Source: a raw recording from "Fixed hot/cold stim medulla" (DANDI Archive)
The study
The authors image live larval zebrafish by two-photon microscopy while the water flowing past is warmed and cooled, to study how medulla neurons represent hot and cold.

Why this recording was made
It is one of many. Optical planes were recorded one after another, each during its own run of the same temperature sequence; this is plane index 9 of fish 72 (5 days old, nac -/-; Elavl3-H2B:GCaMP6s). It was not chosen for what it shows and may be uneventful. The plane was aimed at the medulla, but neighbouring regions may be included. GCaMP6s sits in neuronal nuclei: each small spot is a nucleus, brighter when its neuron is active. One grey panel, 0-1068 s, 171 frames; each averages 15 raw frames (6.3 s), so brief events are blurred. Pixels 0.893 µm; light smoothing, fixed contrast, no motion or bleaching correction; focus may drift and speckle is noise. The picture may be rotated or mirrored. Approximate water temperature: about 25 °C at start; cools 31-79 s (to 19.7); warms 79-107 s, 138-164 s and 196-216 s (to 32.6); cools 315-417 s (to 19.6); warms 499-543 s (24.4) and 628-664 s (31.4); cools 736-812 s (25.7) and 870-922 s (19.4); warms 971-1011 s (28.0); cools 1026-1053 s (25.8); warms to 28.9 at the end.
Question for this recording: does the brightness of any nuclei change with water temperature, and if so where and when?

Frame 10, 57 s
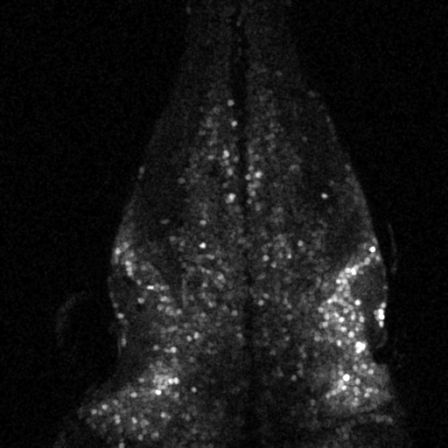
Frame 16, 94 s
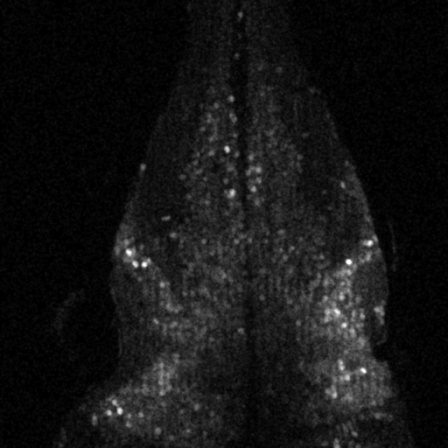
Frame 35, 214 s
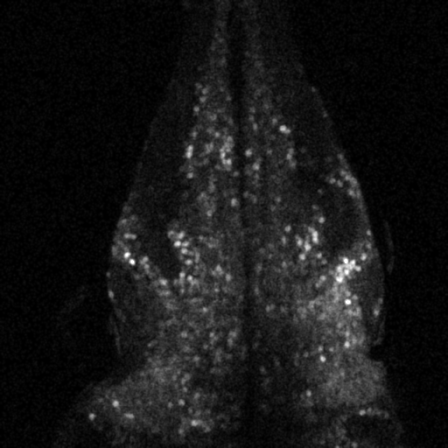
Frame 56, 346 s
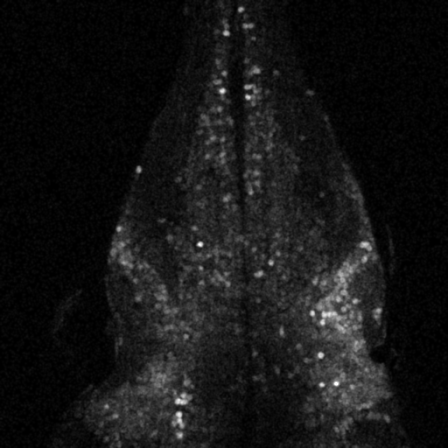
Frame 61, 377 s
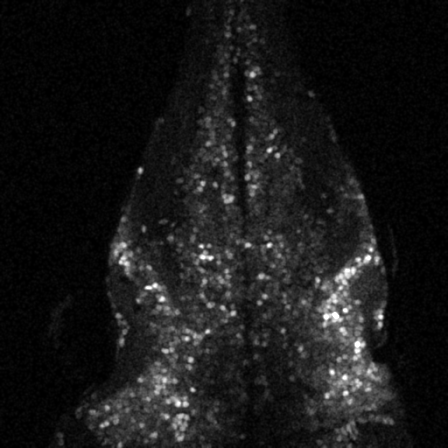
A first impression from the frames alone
Cooling from a mild start appears to recruit the same individual nuclei about 850 s apart. Seen: the bright medial nuclei at 57 s (first cooling) and 905-911 s (fourth cooling) match nearly spot for spot. Matches include a group at the caudal edge of the medial field on the stronger-band side, isolated nuclei opposite, and one very bright nucleus in the stronger-side rostral lobe. At 377-396 s, in the cooling that began from about 32 °C, that caudal-edge group is less prominent and nuclei on the other side of the midline lead. Known: the first and fourth coolings both start near 25 °C and end near 19.5 °C. Inference: a fixed ensemble encodes cooling from mild water, while cooling from hot water draws on a partly different, differently lateralised ensemble. That would make the code depend on thermal history and not only on falling temperature.

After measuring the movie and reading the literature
Repeated cooling lights the same nuclei; focus shifts
Two coolings from mild water 850 s apart light up nearly the same hindbrain nuclei, but the different pattern during cooling from hot water comes with a slide of the focal plane that is large enough to account for it in this recording, so it does not show that the cells remember the earlier temperature.

Many medulla nuclei in this larva brighten when the water cools. The first reader saw that the first cooling (C1, from 25 °C) and the fourth (C4, also from 25 °C) light nearly the same spots, while the second (C2, from 32 °C) differs and leans left, and proposed a code depending on thermal history.

The repeat is real. Over 594 nuclei the C1 and C4 patterns correlate at 0.88 at matched temperature, against about 0.6 with C2; shuffling gives at most 0.26. The order holds in 6 of 6 movies from three fish. Repeated stimuli driving the same sensory cells is the ordinary expectation.

The history claim is not supported. The decisive test, frames from mild and hot starts matched for depth, temperature and phase, cannot be run here. Tissue with responsive nuclei masked shows the same ordering (0.89 against under 0.8), so C2 was imaged at another depth. With neighbouring plane 8 as a ruler, plane 9 slides one way on warming, the other on cooling, and relaxes in holds; C2, the largest cooling, goes furthest. In the one adjacent pair, plane 9's C1/C4 nuclei are better found in plane 8 during C2 (0.26-0.30) than during C1/C4 (0.11-0.14), with a weaker effect in reverse. The leftward swing also arises inside C4 alone in 3 of 3 planes of this fish, and the right caudal group is not weaker in C2. Of 158 nuclei shared by the C1 and C4 ramps, 131 also join the C2 ramp.

Evidence against a pure focus account must be stated. Predicting C1-C2 similarity from same-history pairs, focus suffices in 3 of 6 movies including this one, but observed similarity is lower by 0.08-0.17 in the other 3. In fish 85 only 61 of 116 shared nuclei join the C2 ramp. Unphased depth-matched pairs also leave C1-C2 lower. C2 is longer and larger, and recruits about twice as many nuclei as C1, so intensity of cooling may explain this remainder without any memory. Convergence of C2 and C4 late in the cold hold (0.88) fits focus, but also fits history washing out.

Single-plane imaging, with 6.3 s averaging and no motion correction in the clip, could thus produce the apparent change of ensemble; lateral registration cannot undo an axial slide. The physical cause of the slide is inferred. The record reports no result and no paper was found (searches). The nearest opened paper, PMC7318612, describes axial motion artefacts in two-photon imaging; what remains here is a caution that in this dataset the slide is locked to the stimulus. A ramp-only history effect keeps about 13 %.

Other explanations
1. Thermal history selects partly different neurons (first reader). For: in 3 of 6 movies C1-C2 similarity is 0.08-0.17 below the focus prediction, most clearly fish 73, where texture is 0.85 but r is 0.58; in fish 85 only 61 of 116 shared C1/C4 nuclei join the C2 ramp; C3, also from hot, resembles C2 at the same temperature (0.63-0.88), but C1 was not compared at that temperature. Against: in the main movie focus is sufficient and 131/158 shared nuclei join C2. About 15 %.
2. Size, duration and phase: C2 is larger and longer, so more nuclei join. For: 419 nuclei against 212; 134 of the 215 not seen in C1 do respond in C4, though focus also changes during C4. About 60 % that this contributes; could also explain the 3 movies where focus is insufficient.
3. Chance, bleaching or slow drift. Against: shuffle maximum 0.26; slow drift would make the 850 s pair least similar. Below 2 %.
4. Lateral misregistration alone. Against: rigid plus local registration; neighbouring-plane evidence is axial. About 3 %.

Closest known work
Nearest opened: PMC7318612 (opened): axial motion changes the intensity of regions of interest in two-photon imaging and must be told apart from activity. Same artefact class; there it follows locomotion in mouse cortex and concerns boutons, and the authors say somata change little for a few microns; here it follows water temperature in fish and is large enough to change which nuclei are seen. What is left as new is only this dataset-specific caution.
PMC12151342 (opened, passages only): larval zebrafish thermal behaviour, same Elavl3-H2B:GCaMP6s line, mixed-selectivity neurons; no comparison by starting temperature in the passages read.
PMC9946826 (not opened, abstract opening): mouse cortical neurons responding to cooling and/or warming; other animal and region.
PMC10624821 (not opened, abstract opening): Drosophila thermosensory ON transients independent of absolute temperature; other animal.

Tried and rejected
Focus matching inside C1 and C2 ramps: depth index does not overlap at equal temperature. Binning cold pairs by depth difference without phase matching: at matched depth C1-C2 is only 0.38 on average against 0.66 for C1-C4, which taken alone goes against focus, but those pairs mix ramp with hold. At best texture match (0.88) C1-C2 is 0.67, also against focus, again not phase matched (frames 14, 71). Laterality does not follow depth across all of C2 (r -0.23). The 20.5 °C row of fish 73 is discarded, since C1 does not reach it. Cross-plane correlations are low (at most 0.44), so only their order is used.

